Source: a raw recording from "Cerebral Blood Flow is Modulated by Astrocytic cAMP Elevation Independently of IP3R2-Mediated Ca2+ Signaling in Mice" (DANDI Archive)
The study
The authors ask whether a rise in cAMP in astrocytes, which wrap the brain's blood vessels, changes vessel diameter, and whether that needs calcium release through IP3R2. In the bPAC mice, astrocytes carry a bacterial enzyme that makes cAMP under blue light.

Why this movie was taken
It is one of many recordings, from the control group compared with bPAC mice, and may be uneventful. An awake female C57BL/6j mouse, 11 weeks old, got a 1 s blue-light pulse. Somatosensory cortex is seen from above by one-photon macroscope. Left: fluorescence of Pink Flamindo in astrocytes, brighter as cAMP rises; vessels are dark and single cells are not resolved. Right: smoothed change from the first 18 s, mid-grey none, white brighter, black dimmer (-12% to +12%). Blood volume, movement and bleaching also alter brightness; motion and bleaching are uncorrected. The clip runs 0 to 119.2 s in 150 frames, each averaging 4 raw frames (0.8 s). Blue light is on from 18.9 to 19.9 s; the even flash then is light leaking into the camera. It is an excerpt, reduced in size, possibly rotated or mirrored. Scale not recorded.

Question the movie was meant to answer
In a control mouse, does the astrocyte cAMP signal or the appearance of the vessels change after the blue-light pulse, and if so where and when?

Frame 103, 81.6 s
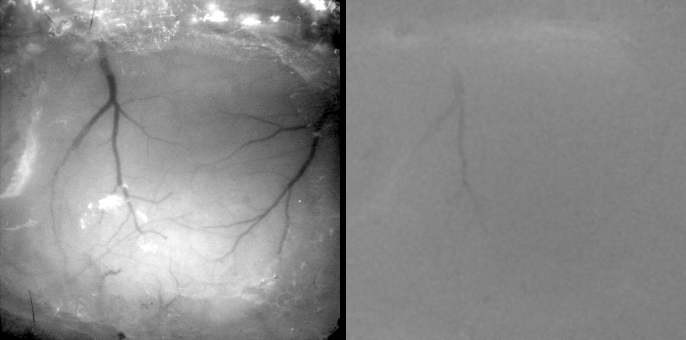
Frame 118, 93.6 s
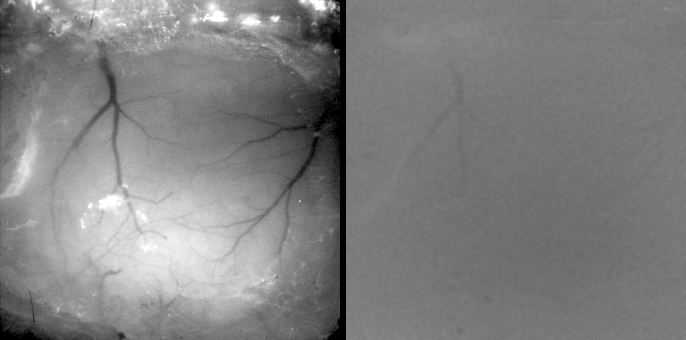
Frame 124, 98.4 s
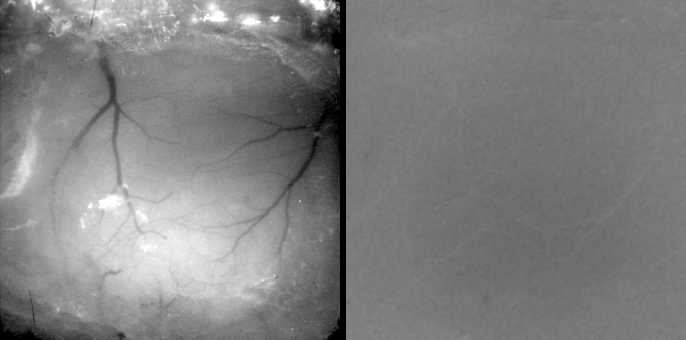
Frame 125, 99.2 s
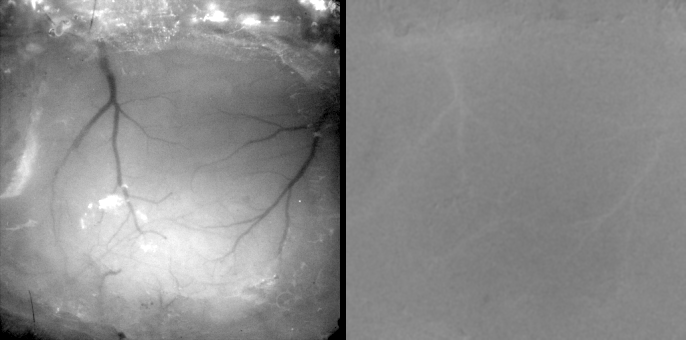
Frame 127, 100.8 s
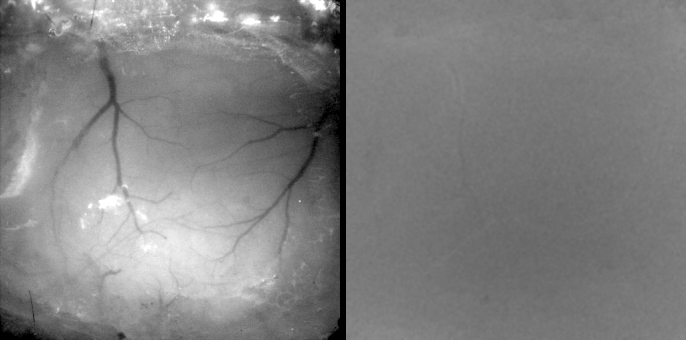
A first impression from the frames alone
One pial tree dilates and darkens for about 15 s while its neighbour keeps its width. The tree goes from about 3% narrower than baseline at 76.8 s to about 4 to 5% wider at 86 to 87 s, then returns by about 97.6 s. It is more absorbing throughout, whereas blur would make a vessel wider but shallower. The other tree stays within about 2%. In other awake mice, pial arteries dilate within seconds of movement and veins widen slowly, so an arterial tree next to a venous one is the likely reading. It starts about a minute after the pulse and follows brain movement at 74 to 80 s. It shows that vessels in this control preparation can visibly dilate, which makes the lack of a light-locked dilation more informative. No clear Pink Flamindo rise accompanies it.

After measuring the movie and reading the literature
One vessel tree widens after the brain shifts
About a minute after the light pulse in one control mouse, one of two trees of surface brain vessels widened by about 4% for some 15 seconds just after the brain shifted, much as surface arteries are known to do when awake mice move, but the link to movement rests on two events in this one animal.

What could not be shown comes first. The metadata I read hold no behaviour record, vessel type cannot be told at one wavelength, and in two other awake control mice 0 of 10 detected movement bouts were followed by a clear dilation. The dilation itself is real; its cause is inferred from two events in one animal.

This control mouse lacks the light-driven cAMP enzyme, and its vessels show no widening locked to the pulse: over the next eight seconds the left tree stays within 0.6% of baseline. About a minute later that tree does widen. From 81.6 to 88.8 s, 4 of 4 upper sites were 2 to 4% wider by Gaussian fit and 3 to 5% wider by a model-free measure, while 0 of 6 sites on the right tree widened. The difference, 4.8%, lies far outside the earlier range (-0.7 to +0.9%), and an artificial 4% dilation of the right tree was recovered at four sites. The two distal left sites were weaker. The peak came at 86.4 s and width was back by about 97 s.

Blur cannot explain this. It makes vessels wider but shallower, leaves absorbing area unchanged and affects the right tree at least as much; here width, depth and area rise together in one tree. Averaging four raw frames would blur both trees, and only during movement.

The brain shifts between 74 and 80 s, and both trees pale as it does so. In a second recording of this mouse, a shift at 99 to 107 s is followed by the same change in the same tree. Counting sustained bouts with enough frames afterwards, the left tree widened after 2 of 2, by 3.3% each, and the right tree by none. The second lies only just beyond its own null range, whose maximum is 2.8%, and partly reflects recovery from a narrowing; short shifts gave 1.0 and 0.4%. Under anaesthesia, without shifts, widths stayed within about 2%, and in a bPAC mouse the same method finds a light-locked widening of 3 to 5% at 4 of 5 sites.

Such dilation is known. In awake mice pial arteries dilate quickly with movement, veins less and more slowly, and most dural vessels constrict; draining and meningeal veins lose haemoglobin early, which fits the paling. An arterial left tree is the better guess, but a refilling vein or coincident vasomotion remains possible.

The source paper could not be found. The practical point is modest: in this one control mouse, spontaneous width changes are as large as the light response measured in one bPAC mouse.

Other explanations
1. Tree A is a vein that empties during movement and then refills past baseline: about 0.25. For: it pales by about 8-10% of area first; the size matches published vein dilation (6.6%); early haemoglobin loss in draining veins is published. Against: it is over in about 15 s, while venous distension lasts tens of seconds.

2. Spontaneous vasomotion or an arousal change coinciding with movement: about 0.3. For: tree A changes width without detected bouts in rec_16130231; 0 of 10 bouts in other mice were followed by a clear dilation. Against: within this movie the dilation is unique and follows the only sustained mid-recording bout.

3. Defocus, tilt or averaging: about 0.03. Against: checks.

4. Delayed effect of blue light: under 0.03. It starts about 60 s late, A width in frames 26-35 is -0.1 to +0.6%, and the second recording of this mouse has its event near 110 s instead.

5. Astrocyte cAMP rise: not supported. Parenchyma near A and near B changes together, -0.9 to +1.2%; a small cAMP change masked by blood volume cannot be excluded.

Rivals 1 and 2 overlap with each other and with the main reading.

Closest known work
Nearest: PMC4181491 (opened). In awake head-fixed mice all pial vessels dilated during locomotion, arteries quickly by 19.7%, veins slowly by 6.6%, and most dural vessels constricted. Same: pial dilation with movement and possible dural paling. Differs: two-photon diameters, known vessel types, recorded running, larger dilation. Left as new: nothing in kind; only that it can be seen in this red cAMP-sensor control recording.

PMC7556878 (passages opened): locomotion drives rapid pial arteriole dilation; arteries outside the limb area dilate less, which could also explain a difference between trees.

PMC11931294 (passages opened): in locomotion haemoglobin rises most in the artery and first falls in draining and meningeal veins. Differs: haemoglobin spectroscopy, not width.

PMC8802326 (passages opened): small movements and whisking drive arterial dilation within seconds, veins over tens of seconds.

PMC10487464 (passages opened): thinned-skull awake controls showed startle-like dilation after blue light, which is not seen after this pulse.

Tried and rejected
Whole-field phase correlation gave shifts pinned near zero, probably by fixed pattern, so local gradient registration replaced it. Defocus, depth-to-width cross-talk and fit-model bias were tested and rejected. A light-locked dilation in this control was not found. A general movement-to-dilation rule across control mice was tested and not found. Fits of the upper-right vessel in rec_16130323 failed at one site and were not used. The crashes in checks were replaced by checks.

